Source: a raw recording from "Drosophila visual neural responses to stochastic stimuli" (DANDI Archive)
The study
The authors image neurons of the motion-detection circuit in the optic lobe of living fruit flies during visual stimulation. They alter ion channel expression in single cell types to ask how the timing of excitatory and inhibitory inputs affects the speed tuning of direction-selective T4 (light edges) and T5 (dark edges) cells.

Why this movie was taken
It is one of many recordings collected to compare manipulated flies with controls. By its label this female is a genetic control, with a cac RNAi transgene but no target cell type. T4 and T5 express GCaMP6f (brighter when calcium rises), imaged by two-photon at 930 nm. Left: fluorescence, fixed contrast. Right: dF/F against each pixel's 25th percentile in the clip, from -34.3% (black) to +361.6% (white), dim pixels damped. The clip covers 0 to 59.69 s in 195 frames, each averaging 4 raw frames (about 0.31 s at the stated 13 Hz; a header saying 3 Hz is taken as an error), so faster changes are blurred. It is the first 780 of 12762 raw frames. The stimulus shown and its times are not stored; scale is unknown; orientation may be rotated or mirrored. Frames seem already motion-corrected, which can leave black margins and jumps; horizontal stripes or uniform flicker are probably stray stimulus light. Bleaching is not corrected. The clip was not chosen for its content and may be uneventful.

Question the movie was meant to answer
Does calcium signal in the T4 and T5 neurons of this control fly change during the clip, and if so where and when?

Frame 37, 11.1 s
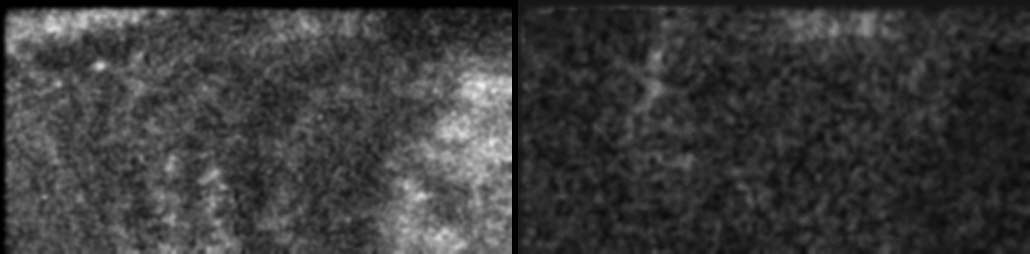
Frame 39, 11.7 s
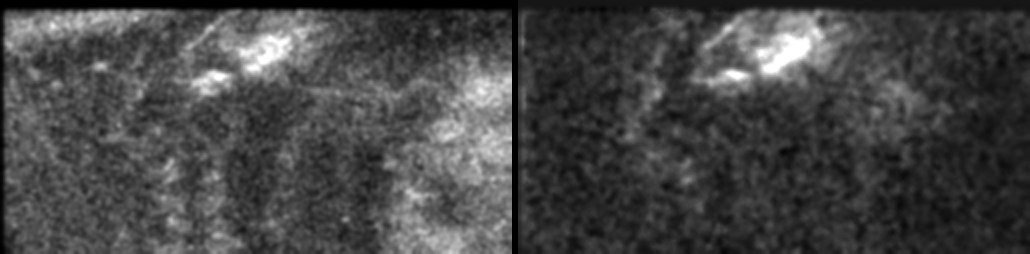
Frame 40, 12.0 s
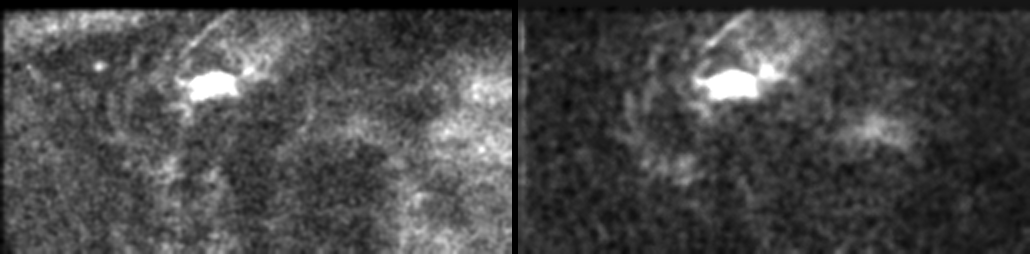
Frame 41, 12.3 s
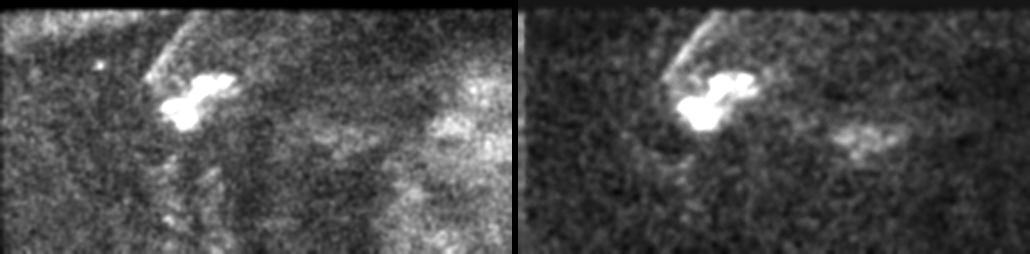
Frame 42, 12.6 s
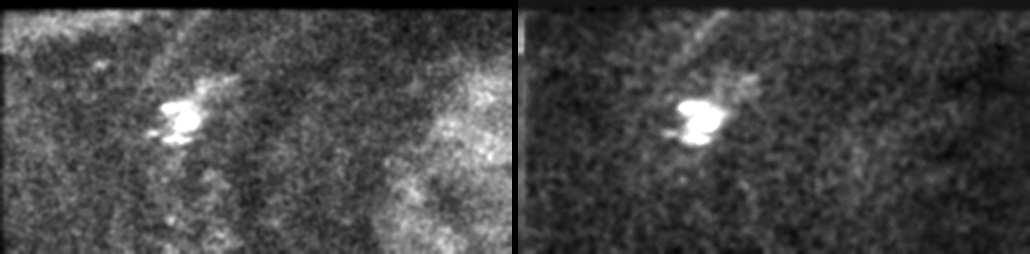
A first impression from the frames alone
Responses fall late in the light ramp in episodes 1 and 2, but early in episodes 3 and 4. From the frames and notes, the light starts changing at about 9, 21, 34 and 45.5 s, while clear activity starts at about 11.1, 23.1, 33.5 and 46.5 s. The delay is thus about 2 s twice, then about zero or slightly negative, then about 1 s. In the third and fourth episodes the light also keeps changing for about 2 s after activity ends, and at 47.7 s it is still well above its later floor. The background does not explain this. Inference: edges that gradually fill or empty the screen may reach the same receptive fields late when moving one way and early when moving the other. The edgeward branch of episode 3 and the edgeward course of episode 4 fit such a reversal. This would give direction information without a stimulus log.

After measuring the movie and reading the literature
Calcium waves reverse when the moving edge reverses
In fly motion-detecting cells, activity swept across the tissue one way during the first two changes of screen light and the other way during the next two, in all 4 of the 4 flies (of 6) where the same tissue could be compared, as expected if edges crossed the fly's view in one direction and then in the opposite one.

What could not be tested comes first. The stimulus log, the 13 Hz data and repeat trials are unavailable, and ramp-onset lags could not be measured in the other five flies because calcium contaminates their stray light. In the main fly alone, no across-direction comparison of the same tissue beats a strict shift null (0 of 4). The reversal rests on agreement between flies.

T4 and T5 cells form a map of visual space, so an edge crossing the screen should light the map in order, and a returning edge in reverse. The first reader saw a timing cue: activity late in the first two light changes, early in the next two. In the main movie the cue is present. Activity follows 10% of the light change by about 2.2-2.8 s in episodes 1 and 2, and by -0.3 to +0.9 s in episodes 3 and 4. The smallest lag, in episode 3, comes from one spot that does not follow the general pattern; most tissue starts near 34.5 s. Exact lags depend on the method.

The better evidence needs no light trace. With at least 150 shared pixels, peak times agree in order within a pair in 10 of 10 comparisons (5 flies) and invert across pairs in 13 of 13 (4 flies). In other2 and other3, across-pair slopes are -1.02 to -1.40, and the sum of the two times varies much less than their difference (SD 0.11-0.32 against 0.87-1.62 s). Average sums agree between flies within 0.8 s. The whole-field order changes sign between episodes 1 and 3 in all six flies, one weakly (other5, p 0.058).

Results against this: only 4 of 13 across-pair comparisons pass the shift null; patch slopes are mixed in several episodes; two small or wide-window comparisons in other5 have the wrong sign; and 8-24% of shared pixels miss the mirror by over 0.7 s. Core windows were chosen after a first look.

Processing is unlikely to create the reversal. I used the fluorescence panel, not dF/F. Averaging four frames blurs 0.31 s, while sweeps last 1-2 s, and neither this, 8-bit scaling nor median subtraction reverses an order. The 60 s excerpt does limit each episode to one trial.

The best explanation (about 93% for reversal, 85% for simple edges) is a light then a dark edge one way, followed by the same pair the other way. Order reversal is seen; the stimulus is inferred. The nearest paper opened, PMC8769539, already maps T4/T5 receptive fields from response timing across directions. Only reading direction back from unlabelled recordings is left as new.

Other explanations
1. Same direction throughout, lag shortened by adaptation, arousal or drift. For: lags shorten with time. Against: order reverses within the same tissue, 13 of 13 comparisons negative, which a common lag change cannot do. About 2%.
2. Smooth gradients correlating by chance. For: the shift null is passed by only 4 of 13 across-pair comparisons and 0 of 4 in the main fly. Against: consistent sign, slopes near -1 and sums agreeing within 0.8 s across flies, which chance gradients would not give. About 3%.
3. Stray light as a poor clock. For: ramp times differ by up to 1.2 s between masks at the 10% level and fits fail in most other flies. Against: the reversal needs no light trace. It cannot explain the order; about 60% that it biases at least one lag by 0.5 s or more.
4. Tissue motion or focus change. For: margins jump near frames 80 and 117. Against: ordered sweeps of 1-2 s at the same clock times in different flies. About 1%.
5. Different cell subtypes active in each episode, without reversal. For: active patches differ between episodes, as direction-selective cells should; off-mirror spots exist. Against: shared pixels mirror their times. About 1% as the whole account, likely as an addition.

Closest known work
Nearest: PMC8769539 (opened, passages). T4/T5 imaged with GCaMP6f; ON and OFF edges cross the full screen at 20 deg/s in four or eight directions; receptive-field centres come from back-projecting responses to eight directions with a 9.6 degree delay correction. Same: response time within a sweep reports retinotopic position. Differs: the stimulus was known. Left as new: only that the reversal can be read back from these unlabelled recordings.
PMC5582866 (opened, passages): T4/T5 in a columnar retinotopic system, preferred versus null direction; single-column stimulation by telescope, not whole-screen sweeps.
PMC13211874 (opened, passages): ON and OFF edges in eight directions used on C2/C3 cells; no sweep-order analysis in the passages read.
PMC7069908 (not opened; abstract opening seen): review of fly motion computation.

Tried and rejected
Piecewise-linear stray-light fits in all flies: poor outside the main movie, so not used for lags there. First background masks: least-active mask noisy, dimmest mask carried a calcium bump. Wide-window pixel correlations mixed in secondary events; core windows were chosen after seeing them, which favours the mirror, so the wide-window values are also reported. Shift null: mostly not passed, reported as evidence against. Patch-level slopes: mixed in several episodes. Comparing light and dark latency: rejected, since the gap within a direction is 12.1-12.4 s but the true epoch spacing is unknown. Full-rate data, repeats and the rest of the recording were not available.

